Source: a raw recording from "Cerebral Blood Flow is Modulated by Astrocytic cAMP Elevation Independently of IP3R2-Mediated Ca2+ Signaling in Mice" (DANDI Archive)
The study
Astrocytes wrap the brain's blood vessels. The authors ask whether raising astrocyte cAMP changes vessel diameter, and whether that needs calcium release through the IP3 receptor IP3R2. In test mice, astrocytes express bPAC, an enzyme that makes cAMP under blue light.

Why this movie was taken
It is one of many recordings, from the control group for the bPAC mice. Female, 12 weeks, ketamine-xylazine anaesthesia; the file metadata lists an Itpr2 mutant strain, but the caption says only control, so IP3R2 status is unsure. Somatosensory cortex is seen from above by one-photon macroscope. Albumin-mScarlet labels plasma, so surface vessels are bright. Left: fluorescence. Right: smoothed change from the first 18 s, -5% (black) to +5% (white). Bright lines along both walls mean widening, dark lines narrowing, one of each movement; slow even brightening of vessels can be background bleaching. Clip 0 to 119.2 s, 150 frames, 0.8 s apart, each averaging 4 raw frames; an excerpt. Blue light 18.9 to 19.9 s; its leak can dim all vessels. Sideways shifts were corrected and broad brightness changes divided out. No scale; orientation may be altered.

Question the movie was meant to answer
Does a 1 s blue-light pulse alter surface vessel diameter or brightness in a control mouse, and if so where and when?

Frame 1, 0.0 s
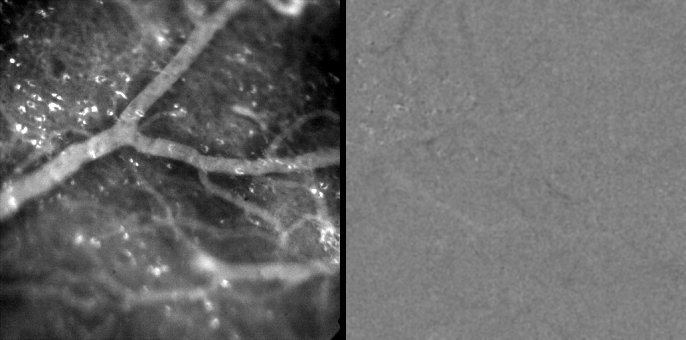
The pial vessels on the surface of the somatosensory cortex carry blood whose plasma is labelled by albumin-mScarlet, so each lumen shines while the tissue between stays dim. A wide trunk meets two large branches at a Y-junction, thinner vessels run below it, and another broad vessel crosses the lower field; form alone does not settle which are arterioles and which venules. The small bright spots and rings scattered over the tissue are possibly perivascular or meningeal macrophages that have taken up labelled albumin.

Arteriolar smooth muscle sets diameter by contracting or relaxing, and astrocyte endfeet, unlabelled here, wrap vessels once they enter the cortex. In test mice, blue light makes bPAC raise astrocyte cAMP. This control asks whether the light alone, or spontaneous vasomotion under ketamine-xylazine, moves the walls.

The vessels are now at rest, about 19 s before the pulse. The change map is almost uniformly grey, with no paired lines along the large walls, although this frame belongs to its own reference period. A faint bright streak along a thin vessel below the junction and a weak dark patch near the trunk probably reflect small fluctuations in plasma signal, residual motion or focus, rather than a diameter change.

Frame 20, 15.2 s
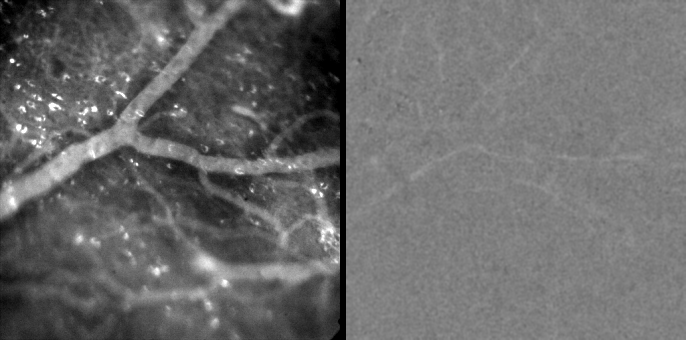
The large vessels around the Y-junction flex before any blue light arrives: they narrow, then re-widen past their starting calibre. Dark wall lines begin around 7 to 8 s, and by 9.6 to 10.4 s the two branches are about 2% narrower and the trunk almost 1%. By 12.8 s paired bright lines have replaced the dark ones on the upper branch, and all three vessels are about 1 to 2% wider than at the start. Now one wall of the trunk and right branch stays brighter, with about 1% of widening left and no dark partner to suggest a sideways shift.

Vessels lying in three directions change calibre together, so a change in blood pressure or breathing that fills them passively is as plausible as smooth-muscle tone. One swing cannot establish a rhythm.

A thin vessel crossing the trunk keeps faster time. Its signal dips at 2.4 to 3.2 s, peaks along nearly its whole course at 7.2 s, dips at 9.6 s and peaks again at 12.8 to 13.6 s, about every 6 s. Spontaneous vasomotion is probable; in other work it is described mainly in arteries and arterioles, near 0.1 Hz (PMC11023696). Breathing or the pulse, too fast to follow at 0.8 s a frame, could also appear as a false slow rhythm. The broad lower vessel shows no clear change. Any light response must exceed this baseline.

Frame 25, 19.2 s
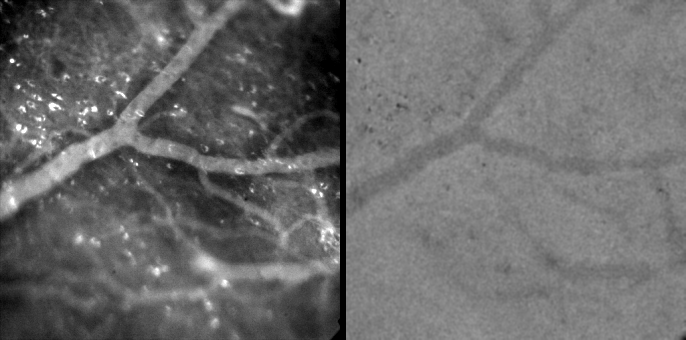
The vessel walls show no visible response as the blue light arrives. Every labelled lumen dims at once across its full width, by about half a percent, including the Y-junction vessels and the broad lower vessel that had been quiet. Many of the bright, possibly macrophage-like, cells darken too. Constriction would instead put dark lines along the walls and spare the centre, and smooth muscle with different tone would not be expected to act in step within one frame. Plasma albumin cannot plausibly fall everywhere this fast, so the dimming is best explained by light leak, which adds background and lowers vessel contrast. It could still hide a small wall movement.

Just before the pulse, the large vessels were easing back from their earlier widening: the two branches were still about 1.5% wide at 16.0 s and about 0.5% by 18.4 s, so their baseline was not flat. The thin vessel that crosses the trunk dimmed around 16 to 16.8 s, then brightened slightly by 18.4 s. It fluctuates separately from the large vessels, perhaps because it is an arteriole with its own vasomotion. Any light response must be judged after the pulse.

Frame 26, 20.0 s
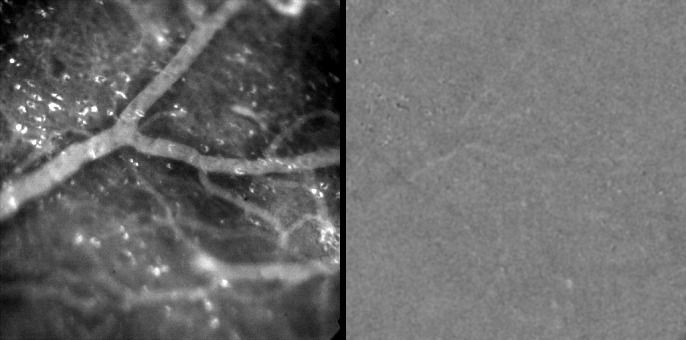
With the blue light off, the vessels are back at their pre-pulse state and show no diameter response yet. The lumens of the Y-junction vessels and the broad lower vessel regain their plasma signal together within one 0.8 s step, and most of the macrophage-like cells recover too. Plasma albumin could not plausibly leave and refill every vessel that fast, so the reversal strengthens the light-leak explanation for the dimming.

The wall of the trunk facing the lower field stays faintly bright up to the junction and into the right branch, with a weaker line on one wall of the upper branch. These lines are one-sided and resemble the faint line before the pulse, so they are probably leftover baseline vasomotion or residual motion rather than dilation.

It is still early: smooth muscle usually takes about a second or more to change a vessel's diameter, so a slower response remains possible.

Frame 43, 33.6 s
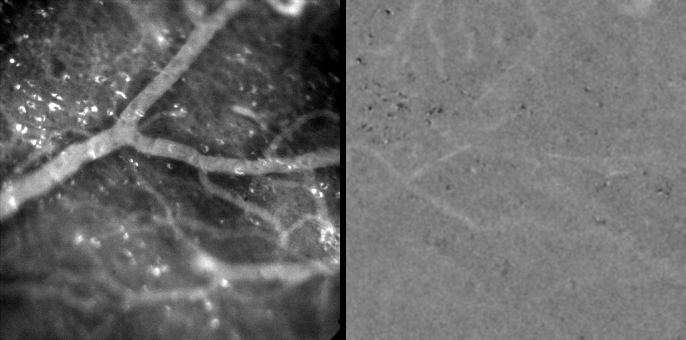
The Y-junction vessels widen briefly right after the light: at 20.8 s a bright line runs along one wall of the trunk and of both branches, which are about 1.6% wider (the trunk 0.8%), and by 22.4 s they are at or slightly below their starting calibre. Blue light alone can relax arteriolar smooth muscle in mice without opsins under ketamine-xylazine, but that dilation spares veins (PMC5290324). The vessels here are of unknown type, were already slightly wide before the pulse, and swung as much without light around 12 to 16 s. A spontaneous fluctuation is therefore likelier, though one pulse cannot exclude a light effect. They widen again, by about 1%, from 28 to 34 s, mostly by movement of one wall.

The thin vessel that crosses the trunk behaves differently. It dips at 20.8 s while the large vessels widen, stays bright from 22.4 to 25.6 s, then darkens along most of its visible course at 26.4 to 28.0 s. The trough at 27.2 s is about twice as deep as any dip before the pulse. It is bright again at 28.8 and 31.2 s. A local loss of lumen, as when smooth muscle contracts and relaxes, is probable, but a change in plasma fraction or flow could look similar in so thin a vessel. The earlier dips make continuing vasomotion the simplest reading; the depth leaves a delayed light effect open.

Several fine vessels brighten as macrophage-like cells darken, perhaps from bleaching of trapped tracer or a small focus drift.

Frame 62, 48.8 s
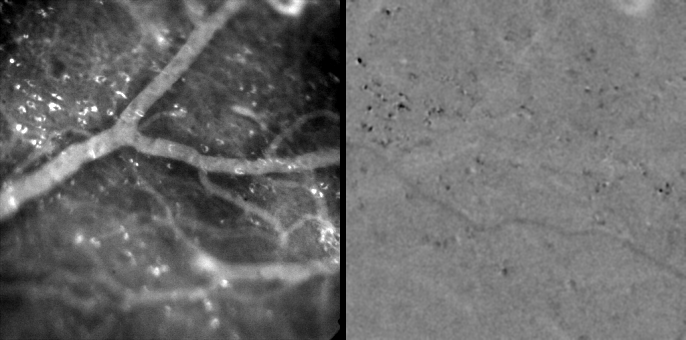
The thin vessel that crosses the trunk keeps fluctuating, with no sustained response to the light. Its plasma signal climbs from 33.6 s to a peak along nearly its whole visible course at 36.0 s, dips at 37.6 s, peaks again at 39.2 s and at 44.0 s, and from about 46 s becomes a continuous dark line that lasts until now. Peaks roughly 3 to 5 s apart are faster and less regular than the classic 0.1 Hz vasomotion. Smooth-muscle activity, probably in an arteriole, could still cause them, as could flow, plasma fraction or a breathing or pulse rhythm sampled too slowly. Similar changes preceded the pulse, so the light need not be the cause.

The large vessels do not hold the widening seen up to 34.4 s. At 35.2 to 36.0 s both branches are about 1% narrower than at the start, and the trunk about half as much; at 46.4 s both branches are about 1.5% wider and the trunk 1%, fading by 48.0 s. One wall moves more than the other, but the three vessels lie in different directions and change together, which a sideways shift would not do. Small swings in pressure or tone therefore fit better than residual motion. The thin vessel darkens while those vessels widen at 46.4 s, so the two do not simply change together. The broad lower vessel stays quiet.

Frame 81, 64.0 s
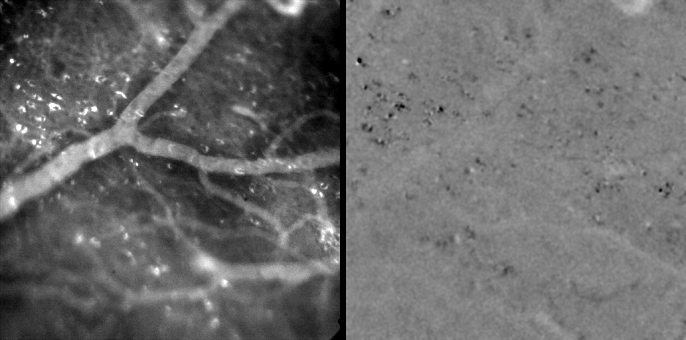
The large vessels stay close to baseline, so about 44 s after the light there is still no sustained widening or narrowing. The trunk and branches remain within about 1% of their starting calibre, and the right branch shows only faint, mostly one-sided wall lines, including a short dark one now.

The thin vessel that crosses the trunk recovers from its dip by 51.2 s, then fluctuates weakly, with small rises at 52.8 and 58.4 s. At 62.4 s it brightens sharply along its whole visible course, and the signal is fading now. Its activity therefore comes in irregular episodes of changing strength, not a steady cycle. Smooth-muscle tone that waxes and wanes could cause that, as could changes in flow or plasma fraction, and none of these requires the light.

Near the broad lower vessel, a faint dark arc and a bright streak have just appeared. They do not pair along its walls, so they may reflect small, blurred vessels or a slight focus change.

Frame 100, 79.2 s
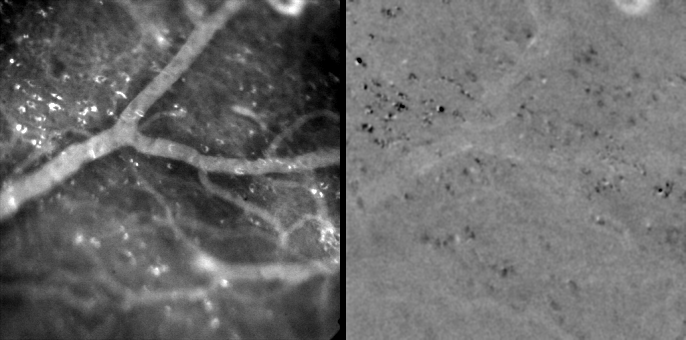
The large vessels make another small, brief swing about 47 s after the light, much like the one before the pulse. At 65.6 to 66.4 s both branches are about 2% narrower and the trunk about 1.5%: a dark line follows the upper wall of the trunk and right branch, and the upper branch darkens along both walls. All three recover most or all of their calibre within one frame, by 67.2 s. They narrow again slightly at 76.0 to 76.8 s, and now the branches are about half a percent wide. The trunk's lower wall brightens now without measurable widening, which fits a slight shift.

The thin vessel that crosses the trunk also darkens from 64.8 to 66.4 s, then swings to a strong peak along most of its course at 68.0 s. Further peaks follow at 71.2, 74.4 and 76.8 s, about 3 s apart, before it nears baseline now. The shared dip could reflect a breath, pressure change or small motion acting on all of them; the later mismatch favours local smooth-muscle tone or flow in the thin vessel. None of this is sustained or clearly tied to the pulse, so spontaneous fluctuation remains the likelier explanation.

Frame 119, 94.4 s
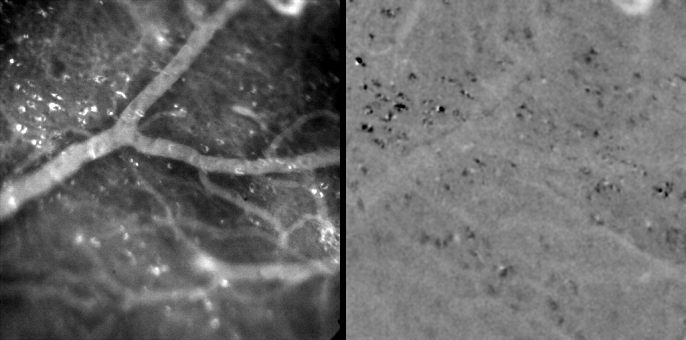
The thin vessel that crosses the trunk goes through two more bright episodes, about 64 and 71 s after the light, while the large vessels settle toward baseline. Its plasma signal peaks at 83.2 s along nearly its whole visible course, has faded by 87 to 88 s except at the far end, and peaks almost as strongly at 90.4 to 91.2 s. A weaker third rise is under way now. A lumen widening as smooth muscle relaxes could produce this, but the vessel is too thin to show paired walls, so a shift in flow or plasma fraction remains possible.

Its far end, toward the broad lower vessel, stays brighter from about 83 s onward, so the segments do not change equally. Local tone could explain that, as could a slow focus or background change, especially as fine vessels elsewhere also show faint bright lines.

The large vessels hold no widening. The branches narrow by almost 1% at 86.4 to 87.2 s, are up to 1% wide at 89.6 s, and are back near baseline now. The delay and the similar swings before the pulse favour spontaneous fluctuation over a light response.

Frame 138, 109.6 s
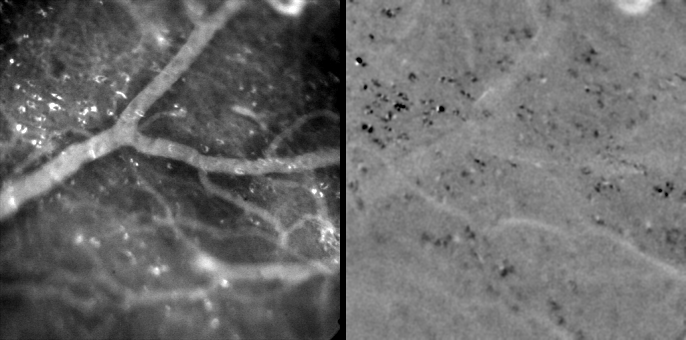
The thin vessel that crosses the trunk goes through its longest bright episode so far, almost 90 s after the light, so the pulse is an unlikely trigger. A shorter rise comes first, at 100.0 to 101.6 s, and fades in its near part by 103 s while the far end toward the broad lower vessel stays bright. From 104.8 s the signal rises again where it crosses the trunk and along its whole course, and it stays high until now, strongest around 108 s. Now the middle and far parts are brightest, while the crossing has weakened. Smooth muscle relaxing at slightly different times along the vessel would probably do this. A passing change in flow or plasma fraction is also possible, because separate walls cannot be resolved.

The large vessels do not share this course. The right branch narrows by about 1% at 99.2 to 100.8 s, recovers, and is about 1% wide now. The trunk's upper wall is dark in many frames, including 104.8 and 107.2 s, and its lower wall is bright, which points to a slight lasting displacement more than a diameter change. The trunk and upper-branch lumens also look faintly brighter across their width, which is probably background bleaching.

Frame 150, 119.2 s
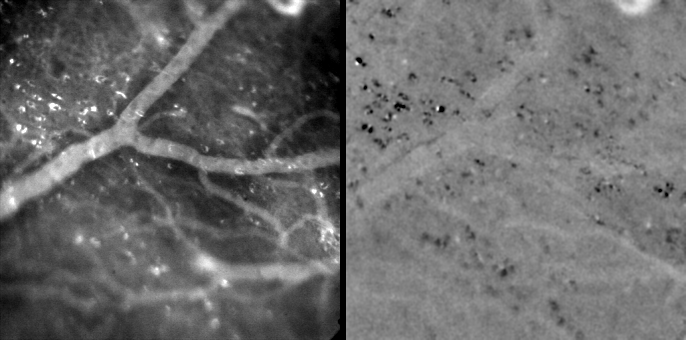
The thin vessel that crosses the trunk ends its bright episode within seconds: its plasma signal starts to fall at 111.2 s, is near baseline at 112.8 to 114.4 s, then returns from about 115 s, clearest now in the middle and far parts. This again fits irregular smooth-muscle vasomotion, though flow or plasma fraction could vary instead.

The large vessels show no lasting diameter change. All three narrow by about 1% between 115.2 and 117.6 s, when the upper walls of the trunk and right branch are dark, and the branches are back at baseline now. The upper branch now has one brighter and one darker wall, which points to slight displacement. Its lumen stays faintly bright across its width, as background bleaching would produce.

About 99 s after the pulse, the only change clearly locked to the light remains the brief dimming attributed to leak. Spontaneous fluctuations precede and outlast it, so this recording gives no firm evidence that light alone dilates or constricts these vessels, although small responses could be hidden among them.

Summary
Pial vessels filled with albumin-mScarlet plasma supply and drain the cortex. Smooth-muscle tone sets arteriolar diameter, and in bPAC mice light would raise astrocyte cAMP to test whether astrocytes alter it. In this control, the Y-junction vessels changed calibre before any light: the branches were about 2% narrower at 9.6 to 10.4 s and 1 to 2% wider at 12.8 to 16 s. At 19.2 s every lumen dimmed together by about half a percent, then almost fully recovered by 20.0 s, as light leak would produce.

Afterwards the trunk and both branches kept making small swings together. They were wider at 20.8 s, around 28 to 34 s and at 46.4 s, and narrower at 35 to 36, 66, 87 and 115 to 118 s, never by much more than 2%. The thin vessel crossing the trunk fluctuated throughout, typically every 3 to 8 s, with peaks at 7.2 and 13 s before the pulse and many after it, including 36.0, 44.0, 62.4, 68.0, 83.2, 90.4 and 105 to 110 s. Its deepest dip came at 27.2 s. Irregular smooth-muscle vasomotion is probable, but flow, plasma fraction, or breathing and pulse sampled too slowly could contribute. By 119.2 s the lumens were slightly brighter across their width, probably from background bleaching.

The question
Partly answered. The blue pulse changed vessel brightness in all lumens during illumination (19.2 s), but the change had nearly reversed by 20.0 s, too fast and uniform for a vascular response. At 20.8 s the branches of the Y were about 1.6% wider for about one frame, and at 27.2 s the thin vessel dimmed more deeply than at any other time. Neither is established as a response: the Y-junction vessels widened as much at 12 to 16 s without light, the thin vessel was already fluctuating, and neither change lasted. Light alone can dilate arterioles in mice without opsins under ketamine-xylazine (PMC5290324), so a small direct effect is not absurd. I saw no sustained change timed to the pulse through 119.2 s. Leak could hide wall movement during the pulse, and slow lumen brightening and small displacement could mask small changes. One pulse in one mouse of unsure IP3R2 status cannot exclude a small effect.

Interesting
1. The thin vessel fluctuates independently of the large ones: once slow drift is removed, their changes are uncorrelated, while the trunk and its branches move closely together. The thin vessel's far end follows its near end by roughly half a frame, about 0.4 s. It may be an arteriole and the Y-junction vessels venules; I am fairly confident of the independence, but not of the vessel types. Faster imaging, breathing and pulse records, red-cell flow direction and labelled smooth-muscle actin would test this.

2. Most macrophage-like cells darken steadily, by a median of about 0.5% at 49.6 s and 1.5% at 119.2 s, while the large lumens brighten slightly. Trapped albumin may bleach while flowing plasma is replenished. Confidence is moderate, because some dark spots have bright partners, suggesting displacement or focus drift. Varying excitation dose, refocusing and co-labelling CD206 would separate these.

3. The curved, bright structure at the field's edge above the upper branch brightens steadily, by about 3% at 119.2 s, and the rise begins before the pulse at a similar rate, so the light did not start it. Tracer could be accumulating in a vessel or perivascular space, but confidence is low: focus, bleaching or edge correction could mimic it. Two-photon stacks over time, with a second plasma dye, would show whether albumin leaves the lumen.

